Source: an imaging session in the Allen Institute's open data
# On a day without learning, the light itself changed one in five targeted motor cortex neurons

This session was meant to show what stays the same. Fifty neurons in the upper motor cortex of a mouse were stimulated, one at a time, with a laser. The mouse was given no task to learn, and the same neurons were then tested again. Most answered as before. Eleven did not: over the last five minutes they sat at 2.7 to 6 times their starting brightness, and one had been stuck there for more than an hour. Several had first passed through episodes in which a single pulse lit them for half a minute instead of half a second.

The likeliest explanation is injury by the stimulating light. The recording shows how that state begins, one cell at a time, and how cells come back from it. It also shows a circuit in which one strongly driven neuron has almost no visible effect on the other sampled cells, although hundreds of cells change their activity together when left alone.

## The circuit and the experiment

Excitatory neurons in layer 2/3 of motor cortex connect to each other and to local inhibitory cells, and they send a strong projection down to the output neurons of layer 5. In related work, mice learned within minutes to move a water spout using the activity of one such neuron, and stimulation with light revealed changes in local connectivity afterwards (Daie and colleagues, 2026 preprint). A session without learning shows how much the same kind of measurement changes by itself.

The mouse was a female of nearly nine months. Her Slc17a6 (VGLUT2) lineage neurons, presumably excitatory, carried the light-gated channel ChRmine and the calcium indicator XCaMP-G. A virus had added a second indicator, jGCaMP8s, which could also label inhibitory cells. One plane of primary motor cortex, 140 micrometres deep, was imaged about 58 times a second.

The session ran for 74 minutes: a 20-minute round of pulses, 12 minutes of rest, a nine-minute break noted only as "water in bowl", 12 more minutes of rest, and a second round. A pulse came every 1.13 seconds, and each target received about 21 per round, in the same shuffled order both times. Pulse times were recovered from the brief glow that each pulse added to the image. The reconstructed order matched the logged counts for all 50 targets. The log lists four neurons per pulse where the recording shows one target, so unrecorded cells may also have been hit.

The targets were followed throughout. The wider population of 749 cells is available only for the second rest. No record of movement, licking or pupil size was available. Below, a cell's "response" is its mean rise in fluorescence from 0.1 to 0.45 seconds after a pulse, as a percentage of its starting brightness.

## A pulse normally gives a large, brief response

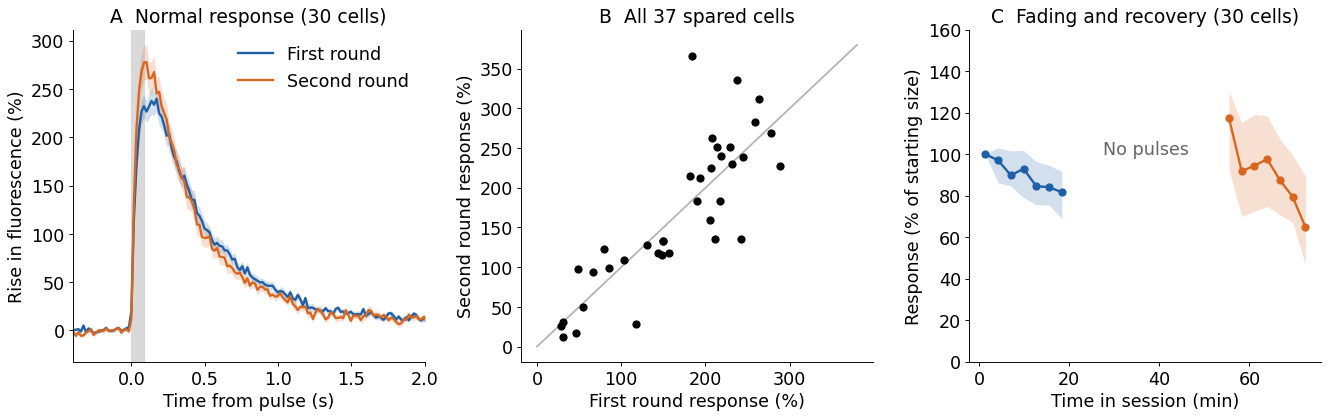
In the first round, 48 of the 50 targets responded to their own pulses, with a median response of 170%. They seldom failed. On 89% of usable pulses, the target rose further than it did on 99% of pulses aimed elsewhere.

Thirty cells that responded strongly and never developed the bright state define the normal time course (panel A). They reached a median peak of about 260% within roughly a tenth of a second, then decayed with a time constant of 0.45 seconds. By two seconds, about 5% of the peak remained. These cells did not hold activity after the light ended.

The drive was strong by the cells' own standards. Seventeen of the 30 never produced a spontaneous event as large as their average evoked one during either rest. Each pulse therefore probably caused a burst of spikes, followed by ordinary clearance of calcium, although spikes were not recorded.

## Thirteen cells entered a long-lasting bright state

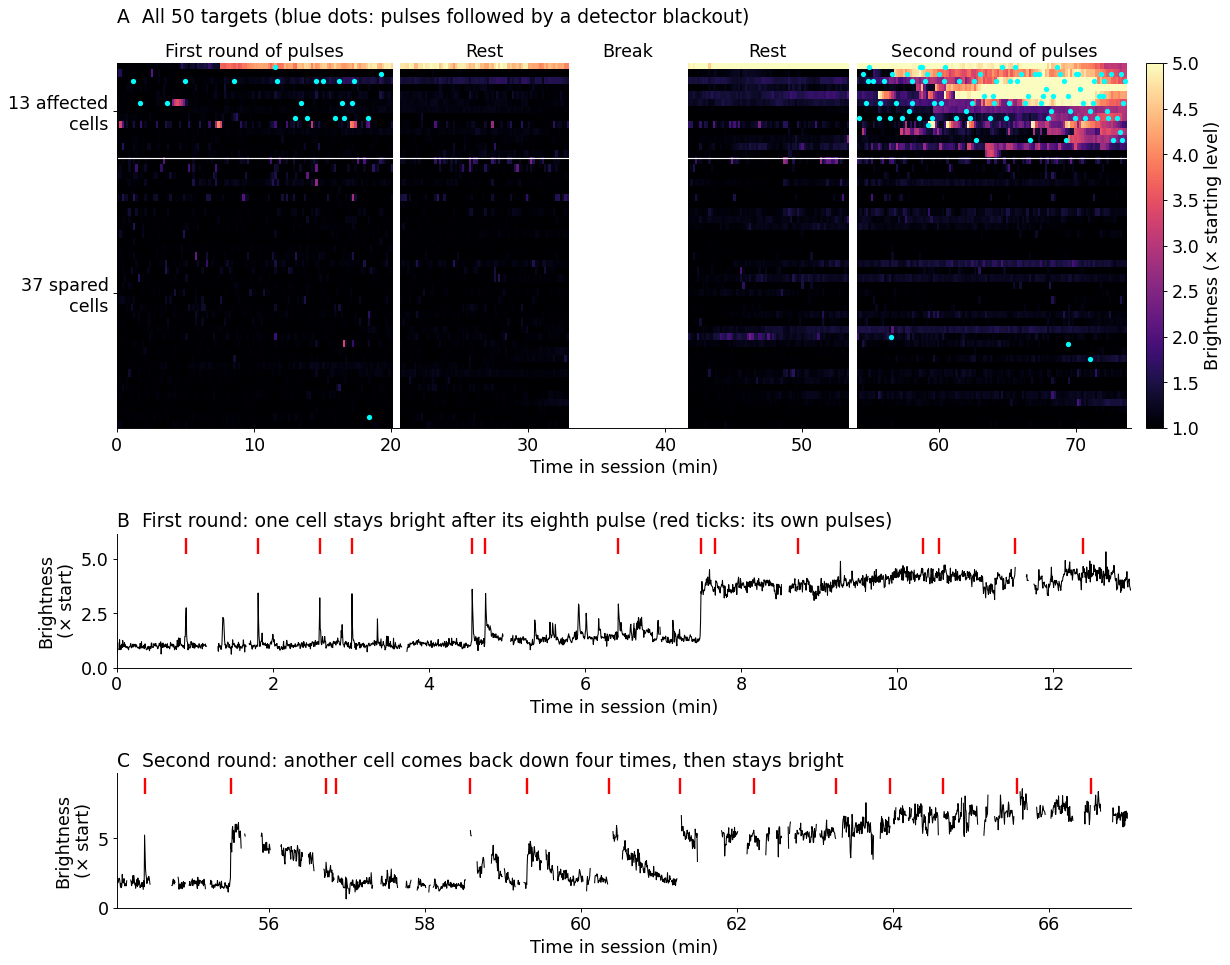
Thirteen targets departed from this pattern during stimulation, staying above twice their starting brightness for at least ten seconds. Three did so in the first round and all 13 in the second (panel A). The other 37 are called spared here.

Most of these plateaus began abruptly. There were 34 sudden onsets in 12 cells, six in the first round and 28 in the second, and they reached a median of 3.4 times starting brightness. Thirty-two of the 34 coincided with a pulse aimed at that same cell, to within a second or two or within a short gap in the recording. Chance predicts three. The other targets did not generally brighten with them. The two rest periods together held only one such onset among the 50 targets.

Cells often came back. Twenty-seven plateaus ended, most of them in four cells, after a median of 35 seconds, and the middle half lasted 24 to 58 seconds. The other seven outlasted their round. The cell in panel C jumped and came down four times in six minutes. After the fifth jump it stayed up. The cell in panel B responded briefly to seven pulses, with a slightly raised baseline after the sixth. On the eighth it rose to about four times its starting level, and it was still bright when the session ended 66 minutes later. In the second rest it was the third brightest object in the field and produced no detectable calcium transients.

Over the last five minutes, 11 targets sat at 2.7 to 6.0 times their starting brightness. The spared cells sat at a median of 1.0, and none exceeded 1.4. A shift in focus or detector sensitivity would not pick out single cells at the moment of their own pulse.

Bright cells also largely stopped reporting stimulation. In seven cells that could be measured in both conditions, the mean response was 142% from a normal baseline and 7% from a high plateau. Either the cells could no longer fire or their indicator was already saturated. Fluorescence cannot tell these apart, and it does not establish that any cell died.

## The bright state looks like injury by light

Persistent firing is an attractive reading, because motor cortex can sustain activity for seconds while an animal prepares to move. During the second rest, 19 of 710 untargeted cells stayed above twice their baseline for ten seconds or more. Most of those traces were ragged or noisy, and none stayed up for two minutes. But one jumped about fivefold for 18 seconds, so some of the targets' shorter plateaus could be real firing. Three further observations point towards injury for the lasting ones.

First, the affected cells seem to have given off flashes. On 114 occasions all 50 signals went flat together just after a pulse, typically for three to five seconds, as expected when a light detector shuts down to protect itself. These blackouts rose from 21 in the first round to 93 in the second, erasing a tenth and a third of the record. In all, 110 followed pulses aimed at the 11 cells that ended up bright, although those cells received only 22% of the pulses. Four cells set off 70% of the blackouts. Just over half came from a cell that was already bright, but in six cells the first blackout preceded the first plateau, in three by more than half an hour. Blackouts marked vulnerable cells rather than the moment of change, since only about one sudden onset in ten came with one.

Second, the strength of a cell's response did not predict its fate. Over their first five pulses, cells that were later affected responded by a median of 191%, and spared cells by 209%. One target never gave a clear response or a spontaneous event. Yet it set off 23 blackouts and brightened gradually to five times its starting level. Spiking seems unnecessary at that site, though it may not have held a healthy neuron to begin with.

Third, optical properties did predict fate, modestly. Affected cells started about a third brighter than spared cells, and their earliest pulses produced about a third more glow (two related, exploratory comparisons, each with p near 0.01). They may have received more light, or held more protein that absorbs it.

Other work shows that focused femtosecond pulses can trigger calcium waves in cultured cells with no light-gated channel (Day and colleagues, 2006). It also shows that laser damage makes mouse brain tissue itself more fluorescent (Galli and colleagues, 2014). My guess is that both happened here. A pulse occasionally opens a leak in a cell's membrane, calcium floods the indicator, and the cell reseals and pumps it out over half a minute. Repeated hits leave material that absorbs and emits more light, so later pulses do more harm, until repair fails.

Accumulating dose may not be the whole reason that the second round was worse. The logged laser power was unchanged, but the glow from spared cells was about a quarter stronger at the start of the second round than at the start of the first. More light may have been reaching the tissue.

## The spared cells tired a little and recovered

The other 37 cells were far more stable (first figure, panel B). The median cell's second-round response was 98% of its first, in an image about a tenth brighter, and strong responders stayed strong (correlation 0.83). Individual cells still moved a good deal. One doubled its response and another lost three quarters of it, with nothing to learn.

Their spontaneous activity was also steady across the break. They produced a median of 1.2 large events per minute before it and 1.0 after it, and busy cells stayed busy (rank correlation 0.87). The pattern of correlations between them was partly preserved (0.52).

Within a round, responses faded (first figure, panel C). They fell by a median of 18% from the first three pulses to the last few, declining in 26 of the 30 strong responders. The glow from those pulses did not weaken and the cells' baselines did not shift, which argues against loss of light or bleaching. After 34 minutes without pulses, responses were back to 117% of their original size, or roughly 90% to 105% allowing for the stronger light. They then fell by 40% in the second round, partly because the whole image dimmed in its last minutes.

A slow, reversible desensitisation of the light-gated channel would fit, as would a fall in the cells' excitability or in the animal's arousal. Imaging light is known to desensitise another such channel, C1V1 (Russell and colleagues, 2026). It could contribute here, since imaging also paused for nine minutes between the rounds.

## The only strong followers were next-door neighbours

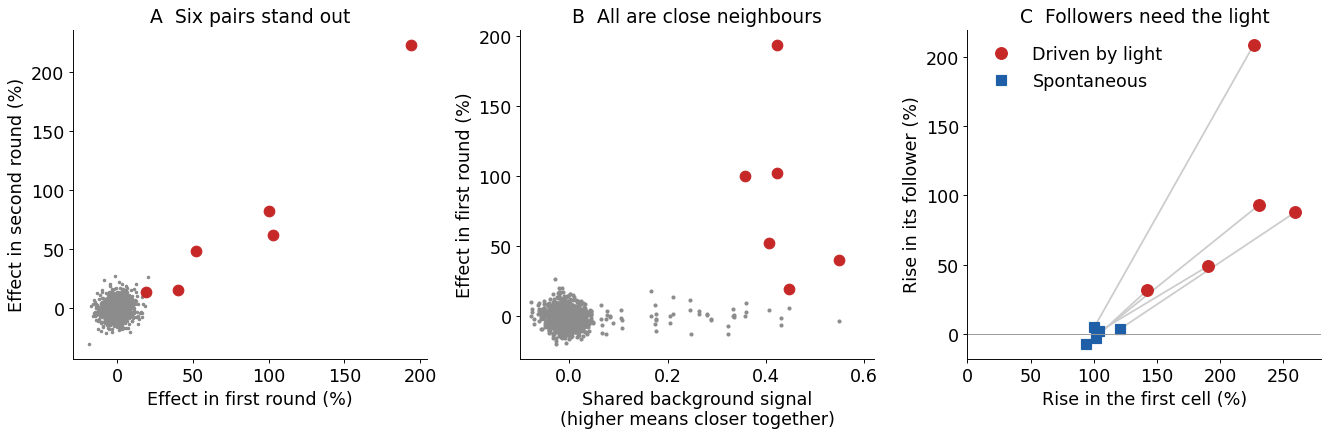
Driving each target while watching the others tests whether one neuron can recruit another. Of 2,352 directed pairs that could be tested in the first round, six showed an effect beyond what shuffled pulse orders produced, allowing for the number of tests. All six were excitatory, with responses of 19% to 194% in the follower, and all six appeared again in the second round (panel A). Two were the opposite directions of one pair, so there were five pairs of cells.

They look like strong, stable synapses, but they probably are not. Cell positions were unavailable, but nearby cells share background fluorescence, which gives a rough measure of closeness. On that measure the five pairs were all among the seven closest of 1,225 (panel B).

The followers also ignored their partners when the laser was off (panel C). Across the five strongest links, light raised the target by 210% and its follower by 94% on average. During 167 spontaneous events that raised the same targets by about 100%, the followers changed by −1 ± 1%. Even the 28 largest events, averaging 170%, left them flat. This also rules out one cell being counted twice, or its fluorescence leaking into a neighbour's signal.

The simplest explanation is that the stimulating light reached the neighbour directly, a known limit of the method (Triplett and colleagues, 2026). A synapse that transmits only very tight bursts remains possible.

Beyond these pairs, a driven neuron left little trace. Other targets dipped by 0.6% on average after a pulse: 0.2% after the most weakly driven third of targets and 0.8% after the most strongly driven. That hints at shared inhibition, but the difference is at the edge of the noise. The remaining pairwise effects agreed only faintly between rounds (correlation 0.09) and were unrelated to how the cells covaried at rest.

The identity of the stimulated cell could be read from the 50 signals on 87% of held-out pulses. Without the target's own signal, accuracy fell to 9%. For targets with no follower it was under 4%, against 2% by chance. In effect, one cell carried the information.

This does not mean the cells are unconnected. A single pair needed an effect of about 20% to be detected, and calcium imaging misses inputs that cause no spikes. With groups of ten targets, Daie and colleagues found excitation within about 60 micrometres and weaker, often inhibitory effects further away. The result here fits a circuit in which recruiting a neuron takes several inputs at once.

## Left alone, the population moves in bouts

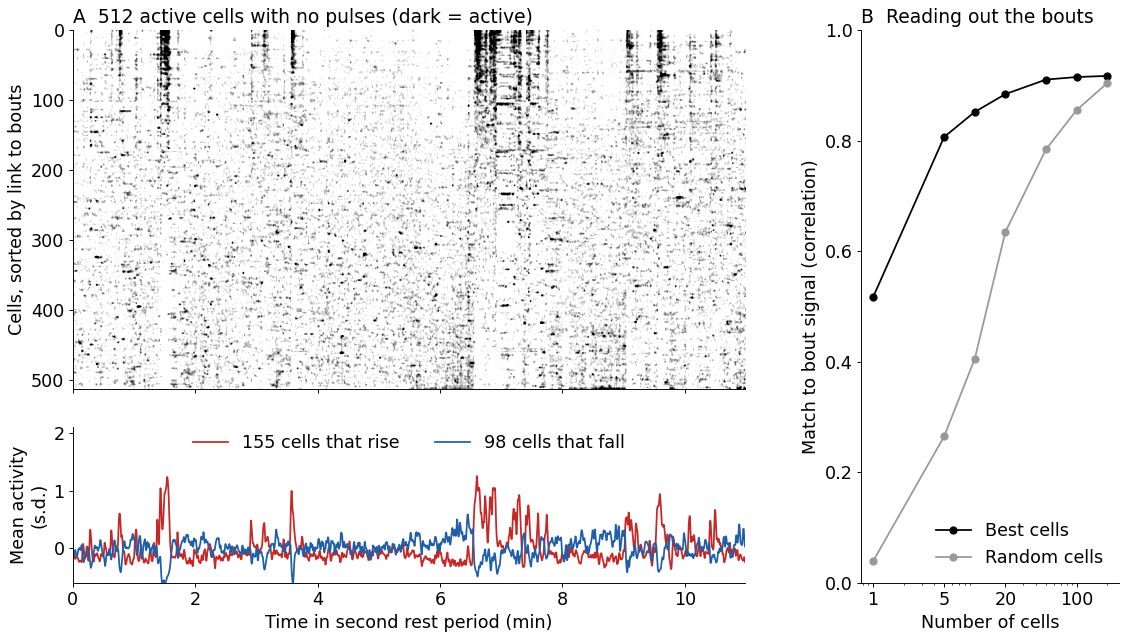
In the second rest, 512 distinct cells of the 749 were clearly active, at a median of 1.1 calcium events per minute. They were mostly independent, with a mean pairwise correlation of 0.01. The strongest shared pattern explained 3.9% of their variance, against 0.7% when the cells were shifted in time relative to each other.

That pattern came in bouts (panel A). Eighteen lasted more than a second, with a median of 3.5 seconds and a maximum of 13, and bouts filled about an eighth of the time. During them, 155 cells (30%) became more active and 98 (19%) less active. Much the same cells took part in both halves of the period (correlation 0.82). The falling group is the less certain, since it numbered from 66 to 119 depending on how much background fluorescence was subtracted.

A few cells were enough to track the bouts (panel B). Five well-chosen cells predicted the bout signal of a separate set of cells with a correlation of 0.81 in held-out time. About 50 randomly chosen cells were needed to do nearly as well.

The cell that was stuck bright offers a gauge of tissue motion, since its signal no longer followed activity. It dimmed by 1.4% during bouts, and most of 48 nearly silent cells changed by under 5%, while the rising cells brightened by a median of 20%. So motion is too small to explain the rise, but the brain probably did shift slightly, which could add to the falling cells' 6% dip. My guess is that bouts mark fidgeting or arousal, delivered by input from outside this patch of cortex.

Only three of the 32 targets found among the active cells belonged to the rising group. The stimulation therefore barely sampled the cells that most clearly act together, and connections among those cells could be stronger than the ones tested.

## What one session can say

In this mouse, a burst in one upper-layer neuron normally ended promptly and detectably recruited no sampled cell except immediate neighbours that the light probably also reached. The large lasting changes occurred inside individual targets, were mostly tied to their own pulses, and needed no learning.

Injury is an inference, since there was no electrical recording or later view of these cells. One session also cannot say whether the outcome reflects this mouse line, the double load of indicator or that day's light delivery, and the fraction affected should not be carried over to other experiments. It does show that a before-and-after comparison can find a neuron brighter, less responsive and apparently cut off from its circuit when the probable cause is the probe itself.

